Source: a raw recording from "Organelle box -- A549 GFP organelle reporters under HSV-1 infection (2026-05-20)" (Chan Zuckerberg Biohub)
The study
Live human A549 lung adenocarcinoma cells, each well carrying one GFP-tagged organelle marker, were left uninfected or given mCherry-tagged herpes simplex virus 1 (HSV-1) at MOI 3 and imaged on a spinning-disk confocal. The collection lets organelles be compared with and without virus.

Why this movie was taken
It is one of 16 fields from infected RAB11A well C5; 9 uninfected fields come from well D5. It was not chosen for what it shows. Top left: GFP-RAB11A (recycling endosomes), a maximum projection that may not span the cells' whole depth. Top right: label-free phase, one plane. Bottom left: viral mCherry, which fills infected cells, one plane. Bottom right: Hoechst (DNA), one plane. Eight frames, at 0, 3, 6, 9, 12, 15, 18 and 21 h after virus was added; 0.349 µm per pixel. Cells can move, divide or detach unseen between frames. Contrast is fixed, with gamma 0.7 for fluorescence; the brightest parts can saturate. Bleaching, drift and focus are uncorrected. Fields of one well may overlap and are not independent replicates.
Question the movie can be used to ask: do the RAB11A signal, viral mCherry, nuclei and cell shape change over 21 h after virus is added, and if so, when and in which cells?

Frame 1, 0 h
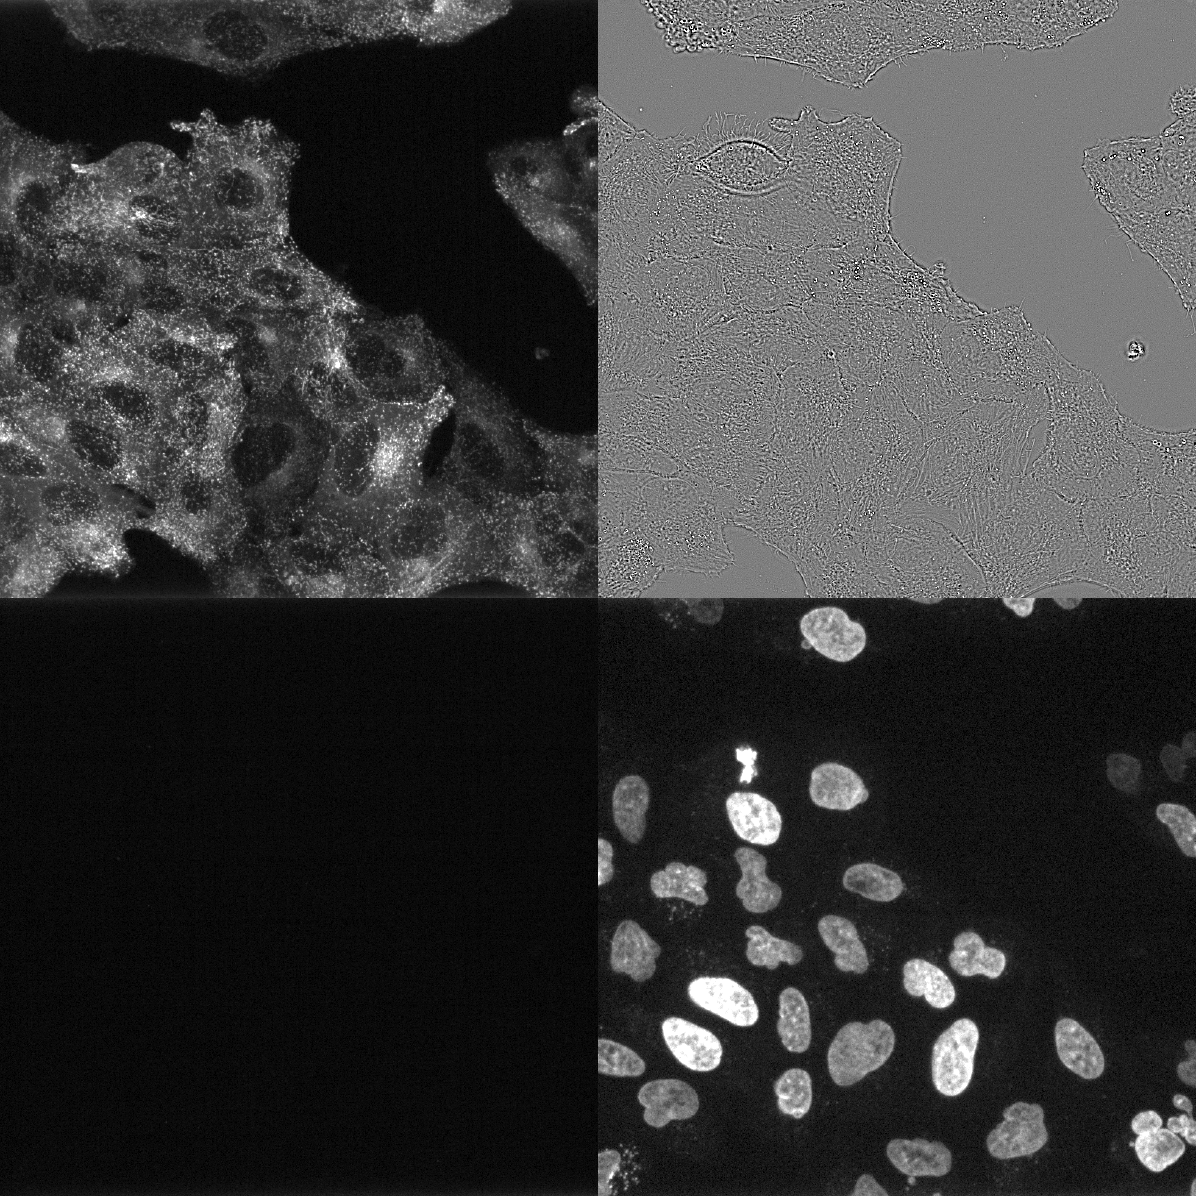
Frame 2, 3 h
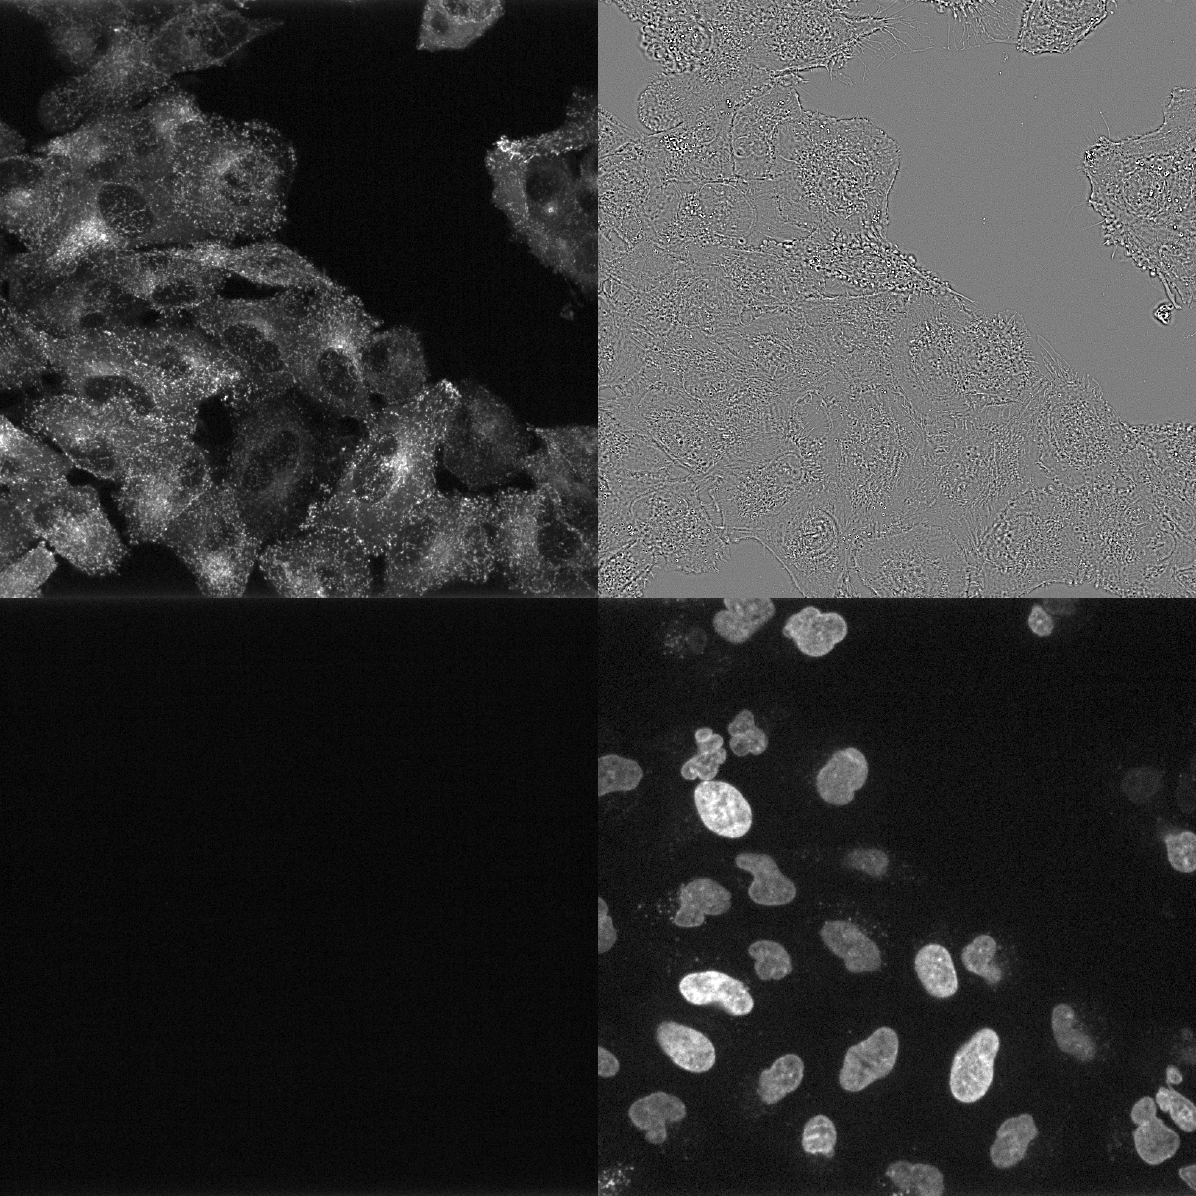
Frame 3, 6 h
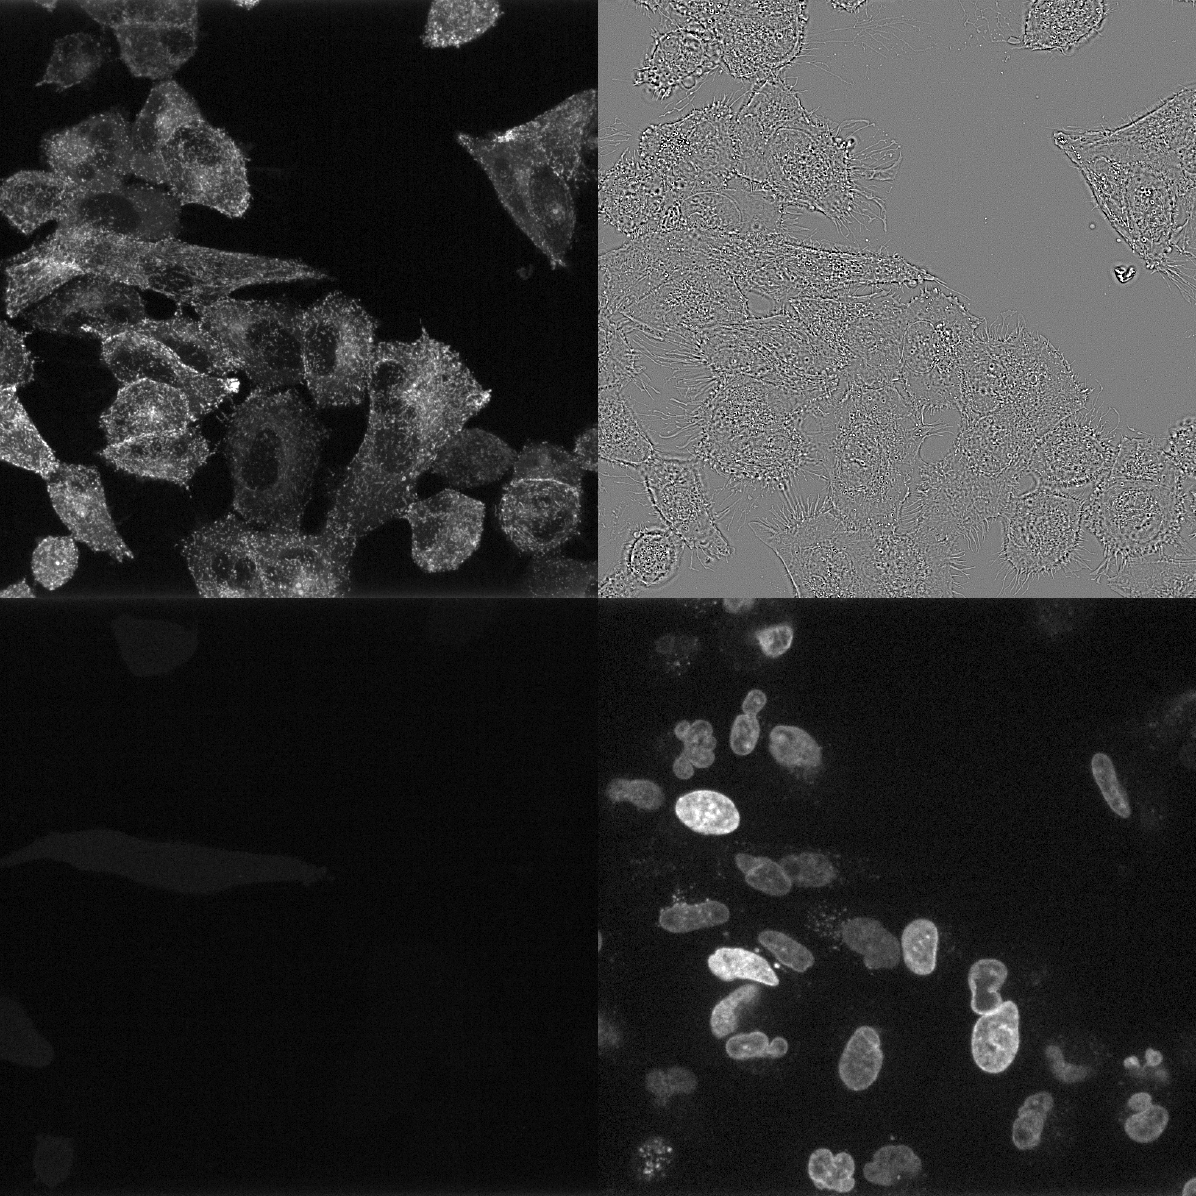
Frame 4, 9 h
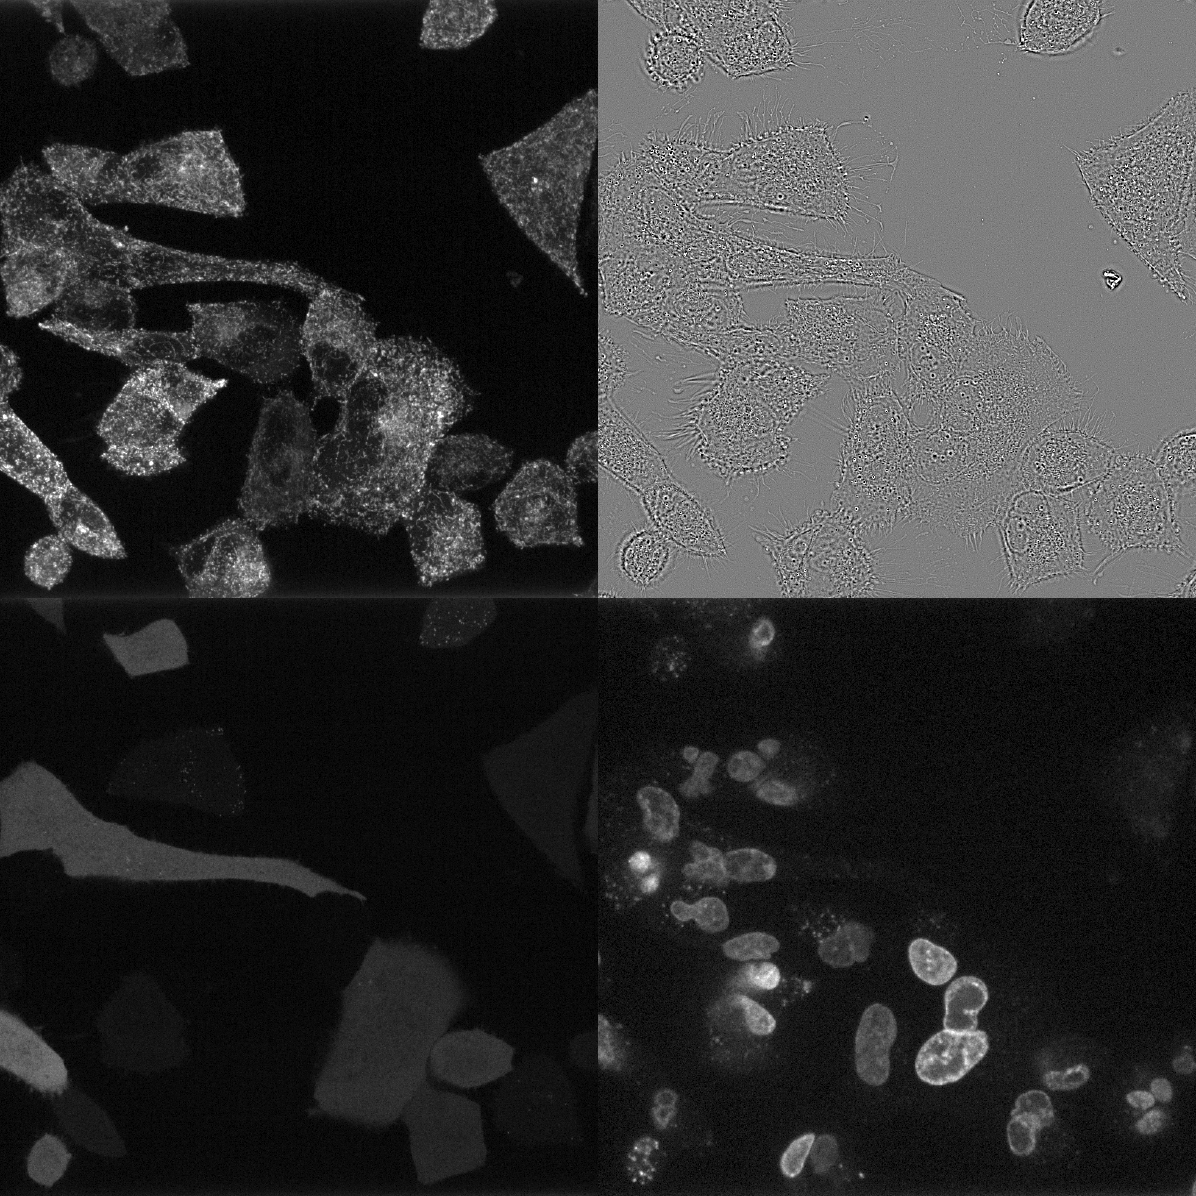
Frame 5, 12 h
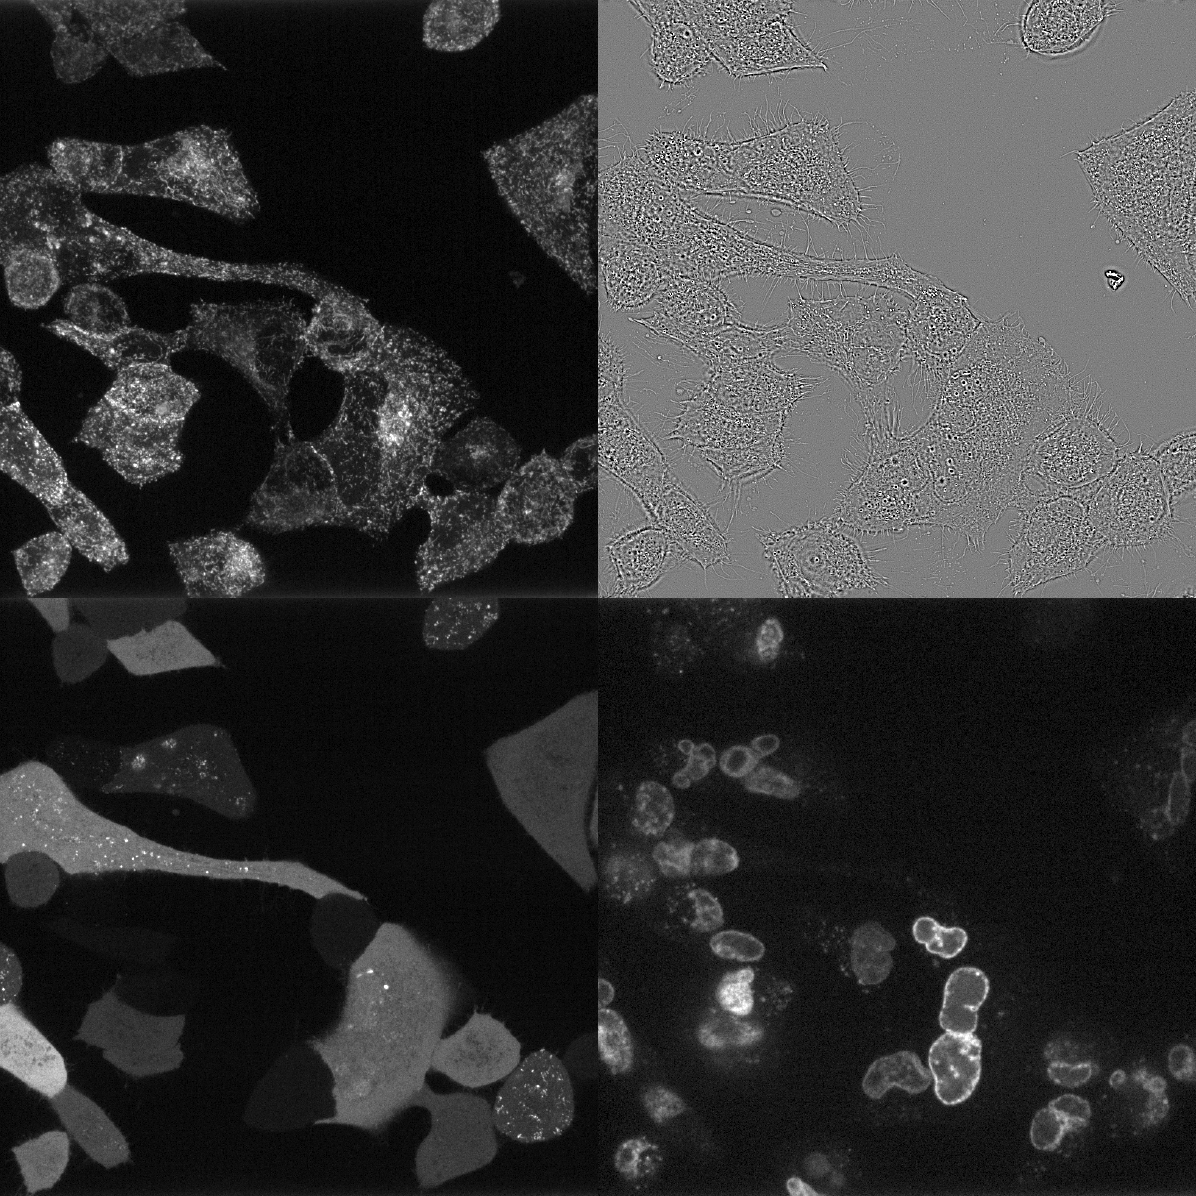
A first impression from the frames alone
Culture-wide retraction precedes detectable reporter. Seen: gaps open by 3 h and islands break apart by 6 h, when only a few cells are faintly mCherry-positive. Earlier measurements recorded cover falling here while uninfected fields gained cover. Inference: entry, incoming virion proteins or immediate-early products could weaken adhesion before the reporter accumulates, or a secreted factor or inoculum component could act on all cells. The near-common timing of shape change contrasts with the widely spread onset of mCherry.

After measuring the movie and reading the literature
Infected cells pull back before the reporter glows
In the one herpes-infected well, three fields lost about a quarter of their cell cover by 6 hours, and ground opened around 27 of 43 tracked nuclei that did not yet show the virus's red reporter, while the one uninfected well kept filling in.

The cause is untested: one infected and one uninfected well, no mock or UV-inactivated inoculum, no conditioned medium, no immediate-early reporter.

What is seen is clear. A549 cells in the infected RAB11A well begin as broad, touching islands. By 3 h slits open between cells in the main field, but its cover barely changes (0.664 to 0.651) and nuclei beside gaps are not clearly commoner than in uninfected fields (29 of 102 against 22 of 113). The break-up comes at 3-9 h. By 6 h cover has fallen 22-25% in 3 of 3 infected fields while it rises in 3 of 3 uninfected fields. Nuclear counts hold, so the same number of nuclei occupies less ground. Phase shows drawn-in edges and retraction fibres on the glass.

Most cells are then dark in viral mCherry: 42 of 128 nuclei are above threshold at 6 h. Linking nuclei between frames, cover around the nucleus drops at 37 of 61 infected nuclei and 10 of 63 uninfected. Among those dark at 6 h it drops at 27 of 43; among those positive, 10 of 18. Thus retraction before visible reporter is common, but 'all cells' is too wide, and two cells in C5_6 are faintly red at 3 h. The measure is neighbourhood cover, not outlined cell area, and many nuclei could not be linked.

Does this precede infection itself? Of 22 dark retracting nuclei still linked at 12 h, 20 had turned positive. The simplest account is an early cytopathic effect in infected cells with a lagging reporter; this is inference, at about 65%. Against it, the size of retraction does not correlate with mCherry at 6 or 9 h in any field, and dark nuclei that retracted were scarcely likelier to be positive by 9 h than those that did not (12 of 27 against 6 of 16). A well-wide inoculum effect or a soluble signal would also give this. Traction by visibly red neighbours alone would not, as 26 of 50 dark nuclei more than 31 µm from any positive nucleus also border gaps. One cluster in C5_13 lacks diffuse mCherry to 21 h yet parts from its neighbours by 6 h; it carries red puncta and remains cohesive.

Artefact: GFP is a maximum projection that may miss thin lamellae, and GFP dims; a threshold mask could exaggerate retraction. Uninfected fields dim similarly yet gain cover, and single-plane phase shows recoil independently. Automated phase cover was insensitive. Frames are not repeated: consecutive GFP correlations are 0.34-0.69.

HSV rounding and contact loss are long known. The nearest paper, PMC7948757, places rounding around late-reporter onset, after ICP0. What is left is a count of early retraction in reporter-dark A549 cells.

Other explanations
(1) Inoculum, medium or handling difference between wells C5 and D5, about 0.15. For: common timing, no correlation with mCherry level, no mock inoculum in the record. Against: cover is not regained by 21 h and viral expression follows in nearly all cells. Not excluded.
(2) Secreted or bystander signal, or traction from neighbours, about 0.15. For: no correlation with own mCherry; a cluster in C5_13 still free of diffuse mCherry at 21 h parts from its neighbours by 6 h. Against: 26 of 50 dark nuclei more than 31 µm from any positive nucleus are also gap-bordered at 6 h, so pull by visibly positive neighbours is not enough; the C5_13 cluster stays cohesive, carries mCherry puncta and is one case. The few late-dark nuclei (3) keep local cover 0.81-0.92 at 21 h; too few to decide.
(3) Measurement artefact (GFP dimming, mask, focus, projection), about 0.05. Mean GFP in the mask falls 70 to 66 in main by 6 h and 68 to 62 in D5_1, which gains cover; phase shows recoiled edges and retraction fibres.
(4) Phototoxicity alone: uninfected fields under the stated same design keep gaining cover and nuclei. Very unlikely.

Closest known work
Nearest: PMC7948757 (opened, passages): HSV-1 with ICP0 and late gC reporters in fibroblasts; cells usually start to round in stage 3, when gC-mCherry appears and after ICP0 is made; wide cell-to-cell variation. Same: shape change after early but around late expression. Differs: rounding by stage, no cover curve, no uninfected comparison of spreading in the passages read.
PMC6249643 (opened): label-free imaging, HSV-1-GFP in HeLa at MOI 10, CPE from 8-10 h; HSV points at 0, 8 h and later, so 3-6 h was not sampled.
PMC5671993 (opened): mCherry HSV-1 at MOI 5 in Vero; onset mostly 100-300 min, varying by more than 3 h; no shape measure in the passages read.
PMC10385634 (opened): ICP4-linked Rap1b/CDC42/cofilin and F-actin remodelling in corneal cells; candidate mechanism only.
PMC10317221 (opened): rounding and broken contacts as classical HSV-1 CPE, absent with a VP22-null virus.
PMC5676043 (opened): velocity and density predict expression; no retraction timing seen.
Left as new: only the count of A549 cells losing surrounding cover at 3-6 h while mCherry-dark.

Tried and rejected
Cell loss as cause (counts steady). Retraction confined to mCherry-positive cells (27 of 43 dark, 10 of 18 positive; lost pixels nearest dark cells 76/80/64% against dark area 74/56/61%). Retraction scaling with mCherry at 6 or 9 h (no correlation). Among dark nuclei, drop did not clearly predict positivity by 9 h: 12 of 27 with drop, 6 of 16 without. A clear 3 h excess of gap-bordered nuclei (29/102 against 22/113). Isolated-component scoring (too few). Phase-texture cover (insensitive). Otsu nuclear counts missed dim nuclei and were dropped. Dark against positive contrast differs by field (gap-bordered 16/30 against 5/7; 15/20 against 1/10; 13/29 against 13/15) and shows no consistent sign.

